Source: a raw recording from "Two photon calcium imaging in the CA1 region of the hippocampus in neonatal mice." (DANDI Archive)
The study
The authors image hippocampal area CA1 by two-photon microscopy in awake, head-fixed mouse pups 5 to 12 days old, in most sessions while recording spontaneous movements. They ask how pyramidal cell and interneuron activity relates to the pup's own movements, and whether this changes with age.

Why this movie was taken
It is one of many recordings in that collection, not chosen for what it shows, so it may be uneventful. It shows the CA1 pyramidal cell layer of a wild-type pup at postnatal day 6, with no stimulus. GCaMP6s (grey, brighter when calcium rises) was delivered by virus at birth and is expressed in both pyramidal cells and interneurons; no marker separates them. One panel, 216 frames, about 0.28 s apart, 0 to 59.75 s; each averages 3 raw frames, so faster changes are blurred. Pixels are nominally 1 µm. Recorded movements: long movement at 0.0 s; twitches at 7.9, 38.8 and 59.3 s; unclassified movements at 16.9-18.4 and 35.3-36.8 s. The authors motion-corrected the data, but body movements can still shift the focal plane, changing what is in view. Edges are trimmed, smoothing is light, contrast is fixed, and bleaching is uncorrected.

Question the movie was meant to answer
Which cells change in brightness during spontaneous activity, when, and how does this relate in time to the pup's movements?

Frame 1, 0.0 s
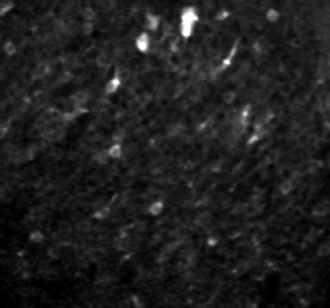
The CA1 pyramidal layer of this six-day-old pup is a sheet of tightly packed, still-maturing excitatory cells with scattered interneurons, wired by synapses only days old. When a neuron fires, voltage-gated channels admit calcium, GCaMP6s binds it and brightens, and the signal then takes around a second or more to fade, so the movie reports bursts better than single spikes. In other work on newborn rodents, limb twitches send sensory feedback through the thalamus and cortex to the hippocampus, where early sharp waves and synchronous cell firing often follow (PMC10217913). The recording asks whether these cells do the same around the pup's own movements.

At this moment, with a long movement logged at 0.0 s, the neuropil glows faintly and most cells are dim, many just faint rings around dark centres, as expected for an indicator largely kept out of the nucleus. With no earlier frame, this cannot be read as rest: the layer could equally be clearing calcium from activity just past. A few somata stand out, including a very bright cluster and an obliquely oriented cell whose brightest pole continues into a process, probably a dendrite. These cells may be active, or may simply carry more indicator or resting calcium; one frame cannot decide, and brightness does not identify interneurons. The test is whether they, and the neuropil around them, fade and others brighten.

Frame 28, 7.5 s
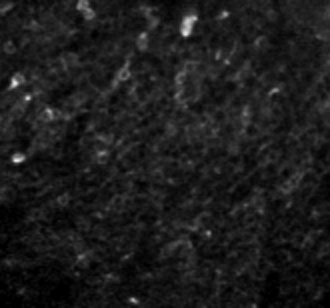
The neurons that stood out at the start were largely carrying calcium from recent firing: most fade while staying in place. Several ring-shaped somata dim within one to three seconds, whereas the bright cell beside the cluster and the oblique cell with its process take longer, perhaps after stronger bursts or with slower calcium clearance. The neuropil dims with them until about 5.8 s, so the layer as a whole was probably coming down from activity around the long movement, whose onset precedes the movie. The cluster dims yet stays brightest, so high indicator content or sustained calcium probably contributes.

Activity then moves to other neurons without recruiting the whole layer. A few cells brighten briefly near 2.5 s. From 6.1 s a small wave begins: a soma with a process lights up beside one that has faded, a handful of neurons along one side follow, and the neuropil rises slightly. It peaks near 6.9 s and is already fading at 7.5 s. This wave comes and goes before the twitch logged at 7.9 s, so feedback from it cannot be the cause; ongoing network activity is the likelier source. Steady neighbours make a focal shift an unlikely explanation.

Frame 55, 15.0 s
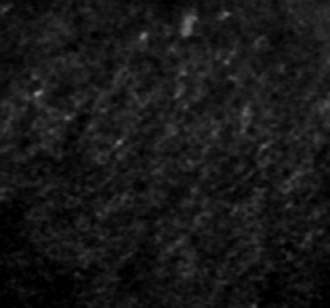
The network fires its broadest burst so far, starting just after a twitch, then falls quiet. The small earlier wave has subsided by 7.8 s; the layer turns upward by 8.3 s, about 0.4 s after the logged twitch, and peaks between 8.6 and 8.9 s. By then many neurons across the layer have gained calcium, including ring-shaped somata and an elongated cell near the one lit earlier, and a thin vertical process, probably a dendrite, follows. The surrounding neuropil brightens too, suggesting shared synaptic drive. This order fits sensory feedback from the twitch reaching CA1; in newborn rats, limb stimulation evokes hippocampal early sharp waves after about 0.2 s, though in only about a third of trials (PMC10217913). A drive shared with the movement, or a wave arising by chance, remains possible after one event.

Recruitment is partial and staggered: some cells are already fading at 10.0 s while a branched process has become brighter. Most then fade by 12.5 s, as expected for calcium clearance. A brief focal shift may have altered some outlines, but the gradual decay argues against it as the main cause. The bright cluster is now much dimmer, so elevated calcium probably supplied more of its earlier signal than indicator content.

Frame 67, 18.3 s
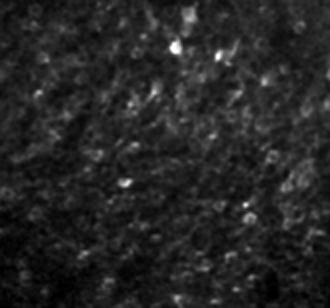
CA1 goes from near silence to a second broad burst, this time during the pup's movement. Until 16.1 s the layer stays quiet. From 16.4 s one neuron begins to gain calcium, and by 16.7 s it fills its soma and a tapering process, probably a dendrite, while a small cell far from it also brightens. These two lead the movement logged at 16.9 s by up to half a second, and GCaMP6s lags firing, so feedback cannot explain them unless the movement began earlier than logged.

Most recruitment comes later: the neuropil starts to rise at about 17.2 s, and between 17.5 and 18.3 s ring-shaped somata across the layer brighten in quick succession. The burst thus begins 0.3 to 0.6 s into the movement, much as the earlier burst began about 0.4 s after its twitch, and the quiet beforehand fits sensory feedback well, though a shared drive remains possible.

Focus probably shifts too: the first neuron loses its process from view at 17.8 s and regains it by 18.3 s, while a nearby ring becomes a filled, very bright soma. Individual changes are therefore uncertain; a gradual decay would support a calcium rise.

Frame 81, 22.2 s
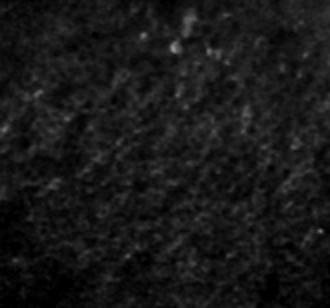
The second burst ends and CA1 returns to quiet, as synchronous firing stops and the neurons clear their calcium. From 18.9 s, just after the logged movement, ring-shaped somata and neuropil fade together over two to three seconds while most visible cells stay in place. This gradual decay supports real calcium rises during the movement, although the sharpest changes between 18.3 and 18.9 s may include tissue settling back into focus.

Not all cells follow the same course. A soma at the edge of the imaged area is bright by 18.9 s and takes about three seconds to fade, so it probably fired late, though it may also have moved into view. The filled soma that brightened during the movement dims slowly and remains among the brightest at 22.2 s, perhaps after a stronger burst, with slower clearance or with more indicator. The neuron with the tapering process fades sooner.

No second wave follows; only a few isolated cells are faintly bright by 21.7 s. Inhibition, synaptic depression or simply loss of drive could explain the ending.

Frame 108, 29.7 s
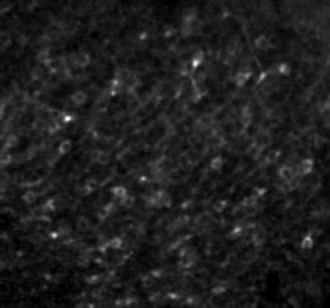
CA1 moves from quiet through scattered single-cell firing into a third broad burst, and this one has no logged movement beside it. The last movement ended at 18.4 s and the next begins at 35.3 s, so feedback from a recorded movement is an unlikely trigger. In other work on newborn hippocampus, synchronous activity also arises without movement, through CA3 or entorhinal input; that is my best guess here, though a small undetected twitch remains possible.

Single cells fire first. A soma brightens by 24.7 s, peaks near 26.1 s and fades; a ring-shaped neuron follows at 26.1 s, and two touching neurons at 27.2 s. Between 28.3 and 29.7 s, many somata gain calcium, with thin processes, probably neurites, becoming visible. Several early cells have faded by then, so the burst is not simply their accumulated signal. One of the touching pair is bright again while its partner has dimmed, showing selective recruitment. Stable landmarks argue against a focal shift as the main cause.

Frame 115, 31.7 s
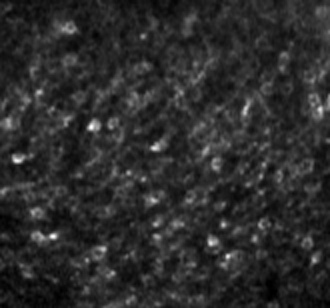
CA1 fires more strongly about two seconds after the last burst began, before that burst has subsided. The layer does not return to quiet in between: by 30.6 s the soma with a process and several other members of the earlier group have dimmed, but scattered somata brighten singly or in small groups from 30.0 s and hold the overall signal up. Then, between 31.1 and 31.4 s, neuropil and many cells across the layer gain calcium abruptly. Two adjacent somata appear at 31.4 s, and by 31.7 s the layer is broadly active, with several newly bright cells.

The sudden, layer-wide step suggests a fresh volley of shared input, probably from entorhinal cortex or CA3, on top of continuing activity, so the two waves may form one longer, staggered event. Membership changes between them, but with so many cells recruited some turnover is expected by chance, and it does not by itself show that the first group was less excitable. Participation does overlap: one ring-shaped neuron dims by 30.6 s and recovers by 31.4 s.

No movement is logged until 35.3 s, which strengthens the case for internally generated activity. Several somata and small bright structures keep their places, so a focal shift is unlikely to explain the whole change.

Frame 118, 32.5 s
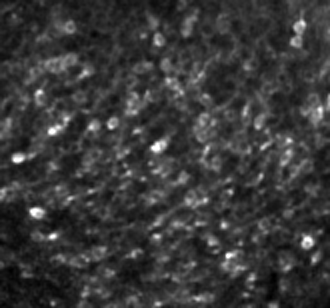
The burst that began near 31.1 s is still spreading, and CA1 recruits more neurons in sequence rather than all at once. A ring-shaped soma and a cell far across the layer brighten by 32.0 s, and the second gains more calcium by 32.2 s. The oblique soma with its process also strengthens, while neuropil and groups of dim rings brighten across the layer. Of two touching somata, one rises from 32.0 to 32.2 s and its partner appears only at 32.5 s. GCaMP6s rises slowly, but that alone is unlikely to explain such a late, abrupt onset, so the partner probably fired later.

Other members are already leaving: one of two neighbouring cells fades as the other brightens, and another filled soma dims. This turnover favours prolonged input or activity passing through local connections over one brief synchronous volley. Many landmarks hold their positions, so a focal shift is unlikely to be the main cause. The next logged movement is still almost three seconds away.

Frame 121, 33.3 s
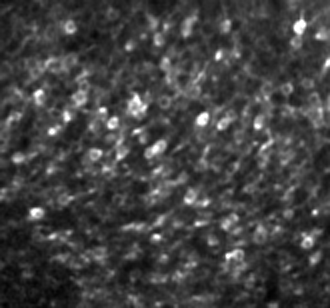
The burst that began near 31.1 s still has not ended: CA1 keeps recruiting neurons faster than earlier participants drop out. A filled soma appears among dim rings in the middle of the layer by 32.8 s. A tight group of somata or neurites brightens by 33.1 s, and another soma near the first new cell follows by 33.3 s. One member of a touching pair strengthens by 32.8 s while its partner then dims, so even adjacent neurons do not follow the same drive, or differ in excitability.

The burst has now lasted over two seconds, which favours prolonged or repeated synaptic input, perhaps sustained by recurrent depolarisation; slow GCaMP6s decay adds overlap between early and late cells.

Focus may be drifting slightly: several dim, sharp rings emerge by 33.3 s, and the oblique soma gains a rounded outline at one end, perhaps a second cell. Many landmarks stay put, however, so most brightening probably reflects calcium. No movement is logged for two more seconds.

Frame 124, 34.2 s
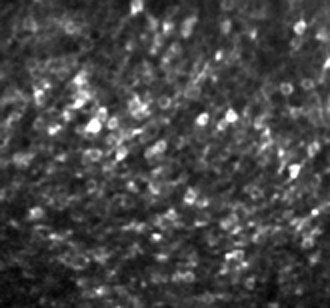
The event that began near 31.1 s enters its fourth second near a plateau, and CA1 sustains it both by adding neurons and by firing earlier participants again. The strongest responder so far is one of these: the soma that lit up with a neighbour at 31.4 s had been fading until 33.3 s, brightens again by 33.6 s and fills to saturation by 33.9 s, well above its first response. A neuron that has just fired is therefore not necessarily refractory; it can be driven harder within about two seconds. A chain of neighbouring somata or neurites gains calcium alongside it. This local grouping could reflect shared input or local coupling, though dim neighbours show that proximity alone does not recruit a cell. Elsewhere, one member of a touching pair rises steadily through 34.2 s, and two distant somata appear by 33.9 s and strengthen.

Meanwhile, a bright soma with a process and several other earlier participants fade gradually, consistent with calcium clearance after their firing slows or stops. Some rings change outline, so a small focal shift may contribute, but stable landmarks and the stepwise rises favour firing. These rises precede the movement logged at 35.3 s by over a second, so its feedback cannot have driven them.

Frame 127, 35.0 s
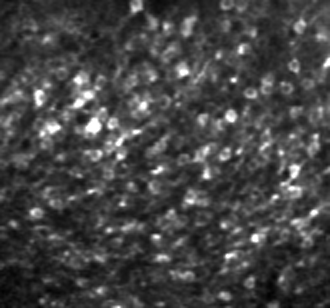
CA1 reaches the top of the long event: layer-wide calcium peaks near 34.5 s and has begun to ebb by 35.0 s, while recruits continue to appear, now spread across the layer rather than concentrated in one group. A ring-shaped neuron brightens by 34.5 s and strengthens by 34.7 s, and another ring farther away rises more gradually. A soma elsewhere is partly bright at 34.7 s and filled by 35.0 s. A tapered cell, probably a soma with the base of a dendrite, and an elongated neighbour gain calcium together. The nearby bright soma and one member of the touching pair meanwhile fade steadily, so new firing and calcium clearance are now roughly in balance.

These staggered onsets favour continuing or renewed synaptic drive over one volley. They begin up to 0.8 s before the movement logged at 35.3 s, so feedback from it cannot explain them; a shared drive that also triggers the movement is possible, as is coincidence. The turn toward decline also precedes that movement slightly, so it need not be caused by it. Some dim outlines change, so slight focal drift may contribute, but the steady landmarks and progressive rises point mainly to new firing.

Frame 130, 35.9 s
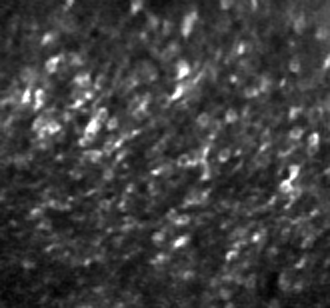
The pup's movement, logged from 35.3 s, now overlaps the tail of the long CA1 event, so tissue displacement and calcium change become hard to separate. Many rings and small somata dim or lose their outlines together between 35.3 and 35.9 s, faster than most earlier decays. Meanwhile, the very bright soma narrows as rings appear at both its ends, and a branched process, probably a neurite, becomes sharper. These changes suggest that the focal plane is shifting through neighbouring cells, while firing probably also declines.

Some cells may still be newly active. An elongated soma with a process is faint at 35.3 s and very bright by 35.6 s, close to a bright soma that stays in place; another, far across the layer, follows the same course. A cell beside a steady bright ring also strengthens by 35.9 s. Either firing or entry into focus could explain these.

The neuropil falls instead of rising. Only 0.6 s has passed, but the two earlier movement-related bursts had begun within 0.3 to 0.6 s, so a response of that kind should already be starting.

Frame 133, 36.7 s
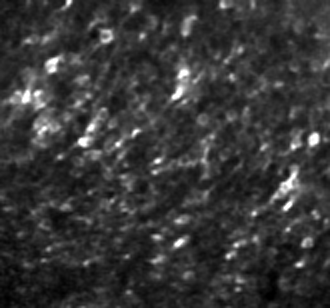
CA1 does not answer this movement with another layer-wide burst. By 36.7 s, 1.4 s after the movement began, neuropil and many ring-shaped somata have continued to dim, whereas the two earlier movement-associated bursts were visible within about a second. Feedback from movement therefore does not reliably recruit the whole layer. The preceding long event may have left synapses depressed or cells less excitable, or this movement may have sent weaker input.

A sparse set of neurons brightens instead. The small cell at one end of the fading oblique soma fills by 36.4 s, a partly filled soma far across the layer fills from 36.1 s, and a ring-shaped neuron goes from barely visible to bright by 36.4 s, with a thin process, probably a dendrite, visible by 36.7 s. Another ring appears with similar timing. These neurons may be firing in response to the movement, but the rings' sharp emergence could also reflect a focal shift. Cells that brighten in place beside stable landmarks are better evidence of calcium entry.

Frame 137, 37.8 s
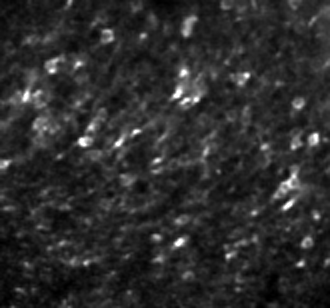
CA1 settles toward quiet after the movement logged until 36.8 s, while a few scattered neurons still fire. Dim ring-shaped somata, the branched neurite and the surrounding neuropil fade gradually through 37.8 s, as expected when shared drive stops and calcium is cleared. This makes a delayed layer-wide response to the movement less likely.

New activity is sparse and staggered. Two short, bright structures beside a bright pair of somata strengthen from 37.0 s, probably the cytoplasm of one or two neighbouring cells. A soma at the edge of the imaged area follows by 37.2 s. By 37.5 s a ring-shaped neuron and a partly filled soma, well apart, have both brightened, and another small soma is clearly visible by 37.8 s.

These late onsets, mostly after the movement ended, could be delayed feedback or independent spontaneous firing. The tissue may also still be settling, but nearby landmarks hold their positions and the new cells stay visible, which favours calcium entry. All precede the twitch at 38.8 s.

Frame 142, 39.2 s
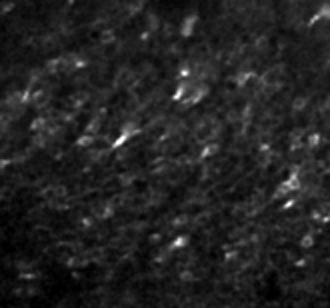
CA1 keeps quieting until the twitch logged at 38.8 s, and then the decline stops. Ring-shaped somata, the small cell at the end of the oblique soma and several of the recently recruited neurons fade steadily from 37.8 s, as firing stops and calcium clears. From 38.9 to 39.2 s the layer-wide signal holds level, although many individual cells still dim. Something is therefore adding signal at the moment of the twitch: either a small new calcium input at about the lag of the earlier movement-related bursts, or fresh tissue moved into focus.

A few neurons become active against the decline before the twitch. One of two bright neighbouring structures strengthens and by 38.6 s looks continuous with the other, so they may be one soma and its process. A process at the edge of the imaged area brightens from 38.4 s, and a soma fills between 38.4 and 38.6 s. Feedback from the twitch cannot explain these.

At 38.9 s that soma briefly looks like a thin process, then rounds again, probably a focal shift from the twitch. Small cells newly visible by 39.2 s are therefore uncertain responders.

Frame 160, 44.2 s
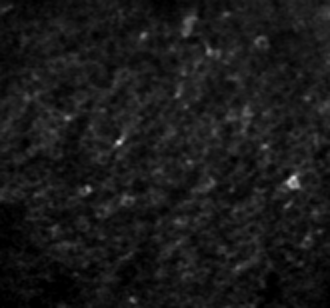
The layer answers the twitch at 38.8 s only weakly: its decline stalls until about 39.5 s, with a scatter of cells brightening, before neuropil and most somata resume dimming through 40.9 s as calcium clears. By 40.0 s a soma with a tapered end and a branched process elsewhere have brightened, and a small elongated structure stays very bright before fading. The stall begins within half a second of the twitch, the lag of the earlier bursts, but far fewer cells take part and the neuropil does not climb. Sensory feedback reaching a few cells would explain it; a focal shift at the twitch, which changed several outlines, could contribute.

Of four well-timed movements so far, the two that met a quiet or nearly quiet layer were followed by broad bursts, the one during the long event's decline by none, and this one by a small rise. Lingering synaptic depression or reduced excitability fits, but weaker feedback or chance remains possible.

From 42.5 s, isolated neurons fire in a nearly silent layer: a filled soma and a distant ring brighten, then dim by 44.2 s. One member of a faded cell group becomes bright abruptly at 43.4 s, is strongest near 43.9 s and still bright at 44.2 s, probably firing anew. With no movement logged nearby, this firing is probably spontaneous.

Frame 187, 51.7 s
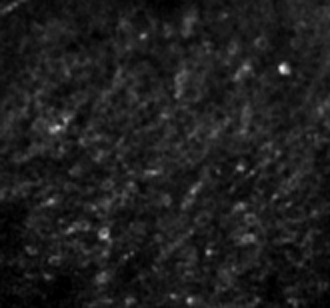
CA1 builds from scattered firing through small groups to a broad but weak activation, again without a logged movement: the last was the twitch at 38.8 s and the next comes at 59.3 s. By 46.7 s a handful of neurons on one side brighten, including a very bright soma with a thin process and several rings, while most of the layer stays dim. This group fades over one to three seconds. A second small group elsewhere is visible by 49.2 s, then from 50.0 s rings and neuropil brighten more widely. This wave crests near 51.1 s, and by 51.7 s it has begun to ebb, although many cells remain active, including one very bright soma.

Some neurons fire more than once: one ring is bright at 47.8 s, dim at 49.2 s and brighter again at 51.7 s. The strong soma from 44.2 s also dims, fires again by 47.0 s, then fades.

Internal drive, probably from entorhinal cortex or CA3, is the likeliest source, and the gradual build-up over several seconds fits activity spreading through more of the network rather than a single external kick. Steady landmarks argue against a large focal shift.

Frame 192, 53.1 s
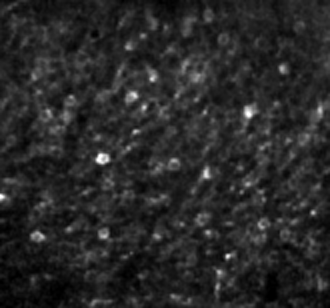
CA1 fires a second, stronger wave about two seconds after the first one began, before that one has faded. The upturn comes between 51.7 and 52.0 s, when neuropil brightens over most of the layer and a soma at the edge of the imaged area lights up; single cells follow. At 52.5 s a ring-shaped neuron that was barely visible gains calcium abruptly and is among the brightest by 52.8 s; several distant somata rise with it. Others follow, including a tapered cell at 52.8 s and a second ring clear only at 53.1 s, as the neuropil reaches its crest.

Neuropil leading the brightest somata fits synaptic input arriving first and driving cells to fire over the next half second. Earlier members meanwhile dim: the very bright soma fades gradually and a bright cell group disappears. Most cells in this wave did not take part in the last one, but the overlap, about one in five of the earlier group, is what chance would give for two sparse waves. Repeated input, probably from entorhinal cortex or CA3, therefore seems to draw cells afresh each time, with no sign that recent participants are spared. Slight focal drift may sharpen some rings, but steady landmarks and stepwise rises favour firing. The next logged movement is six seconds away, so its feedback played no part.

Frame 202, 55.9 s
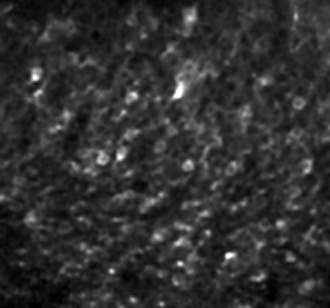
CA1 launches a third and larger wave about three seconds after the second began, while the second has lost only about a third of its rise, so this activation, like the long event near 31 s, builds as overlapping waves. After 53.1 s only a few neurons join. A large soma is bright by 53.6 s, a hook-shaped cell with a process rises from 53.6 s to its peak at 54.2 s, and an elongated soma grows steadily brighter until about 55.0 s, which suggests sustained or repeated firing. By 54.5 s the neuropil and most rings have partly dimmed.

Between 54.7 and 55.0 s the neuropil brightens again with many somata, and the layer climbs through 55.9 s well above the second wave. One soma lights up beside the very bright ring-shaped cell, which is itself fading; other neurons follow, including a ring that is clear only at 55.9 s. The hook-shaped and tapered cells meanwhile decay.

This fits renewed input to the layer. Cells from the second wave join the third about as often as chance predicts, so recruitment looks close to random rather than reserved for fresh cells. Some late outlines may reflect focal drift, but several landmarks hold their places. The next logged movement is at 59.3 s, so its feedback cannot contribute.

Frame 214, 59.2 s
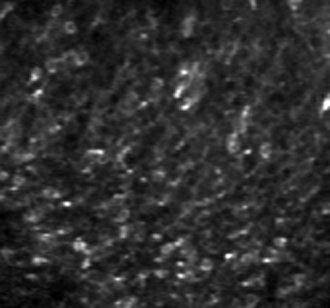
CA1's third wave ebbs only partway before activity builds again, and this new rise starts before the last logged twitch. From about 56.7 to 58.1 s the neuropil and many ring-shaped somata dim together, including a bright neighbouring pair, as expected when shared drive weakens and calcium clears, but the layer stays far above its quiet level. From 58.4 s it climbs once more: new cells light up at an increasing rate, over half of the layer brightens by 59.2 s, and the neuropil rises with them. This looks like the start of a fourth wave, again about three seconds after the last began.

Individual cells show the hand-over. Two close somata or neurites strengthen until about 57.0 s, then fade. A distant soma fills by 57.5 s and is a dim ring by 59.2 s, while a small cell bright at 57.5 s lasts longer. Another small cell appears by 58.6 s, and by 58.9 s a soma at the edge of the imaged area turns abruptly very bright, together with a structure beside a bright pair.

All of this precedes the twitch logged at 59.3 s, so its feedback cannot be the cause; a drive that also leads to the movement is possible. The abrupt late arrivals could include some focal shift, but the gradual neuropil rise points to calcium.

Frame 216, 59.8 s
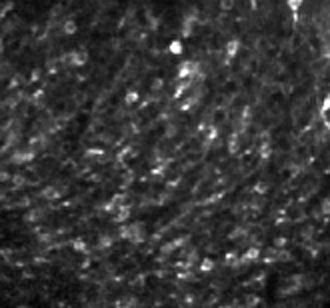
The wave that had been building since 58.4 s accelerates sharply around the last twitch, logged at 59.3 s, and the movie ends while it is still growing. At 59.5 s a soma next to the bright cluster appears where little was visible; by 59.8 s it is filled and among the brightest cells. A ring-shaped neuron on the cluster's other side, two small neighbouring structures and several distant rings strengthen in the same two steps. The neuropil rises over most of the layer with them, faster than in the second before, so this is a layer-wide calcium increase and not only a few cells.

The acceleration within half a second matches the lag of the earlier movement-related bursts and fits twitch feedback, but it lands on a wave that began without it. Feedback adding to ongoing activity, a drive shared with the movement, or the wave's own growth could each explain it. The progressive brightening beside a cluster that stays in place favours calcium entry, although a bright edge cell opens into a ring and some small structures dim, so focus probably shifts too.

Strong recruitment during an already active period weakens the idea that lingering depression kept the layer quiet at 35.3 and 38.8 s. Across the movie, CA1 usually rises soon after a movement, yet its largest activity needs none.

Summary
Neurons in the immature CA1 pyramidal layer fire when synaptic input, arising within the hippocampal-entorhinal network or fed back from movement, depolarises them. Calcium then enters and GCaMP6s brightens, fading over one to three seconds. Here the layer alternated between near silence with isolated firing (15.0, 44.2 s) and broad but partial activations. It was already settling from earlier activity at 0.0 s, and a small wave came and went before the first twitch (peak 6.9 s). Broad bursts then began about 0.4 s after the 7.9 s twitch and 0.3-0.6 s into the 16.9 s movement. Without a nearby logged movement, another burst came at 28.6-29.7 s; before it faded, the largest event rose abruptly from 31.1-31.4 s and peaked near 34.5 s, as new neurons joined and some earlier ones fired again. It was declining as movement began at 35.3 s. The 38.8 s twitch only stalled that decline. Three growing waves, again without logged movement, crested at about 51.1, 53.1 and 56.4 s. A fourth was building from 58.4 s, before the last twitch, and accelerated just after it as the movie ended. Inhibition, synaptic depression or loss of drive could end each event.

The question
The movie answers partly. It shows when cells brighten: scattered somata between bursts, and changing subsets, with neuropil, during broad activity (compare 44.2 with 34.5 s). It cannot say which are interneurons. The link to movement runs mainly one way. Of five movements with a usable lead-in, two were followed within about 0.3-0.6 s by broad bursts (7.9, 16.9 s), one by a weak rise (38.8 s), one by acceleration of a wave already under way (59.3 s) and one by continued decline (35.3 s). Other six-day-old pups in this collection also show layer-wide rises about 0.3-0.6 s after many movements. Yet the strongest activity here lacked a nearby preceding movement (28.6-35.0 and 50.0-56.7 s), as reported for early sharp waves, which can arise without movement (PMC10217913). A few cells led the 16.9 s movement. Five movements, with focal shifts around several, cannot establish a rate or a cause.

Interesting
1. Broad activity came as overlapping waves two to three seconds apart. Most cells differed from one wave to the next, but no more than chance predicts: about a fifth of the cells in the 51.1 s wave joined the 53.1 s wave, the random expectation. One soma fired at 31.4 s and again, far more strongly, by 33.9 s. So recent participants are not clearly less excitable, and recruitment looks close to random. Confidence is moderate. Electrical recordings with cell-by-cell imaging over many waves would test it.

2. Responses to movement were weakest just after the long event: none at 35.3 s, slight at 38.8 s. Lingering depression is possible, but confidence is low, because the layer rose strongly at 59.5-59.8 s despite recent waves. Evoked limb movements at set delays after spontaneous events would test it.

3. The bright cluster dimmed greatly between 0.0 and 15.0 s, then brightened again in step with broad activity (18.3, 35.0 and 55.0 s) to about half its first level. It therefore responds to the network, so bleaching alone cannot explain its dimming; prolonged early firing with slow clearance is plausible. Confidence is moderate. A calcium-insensitive second fluorophore, z-stacks and interneuron labelling would help.

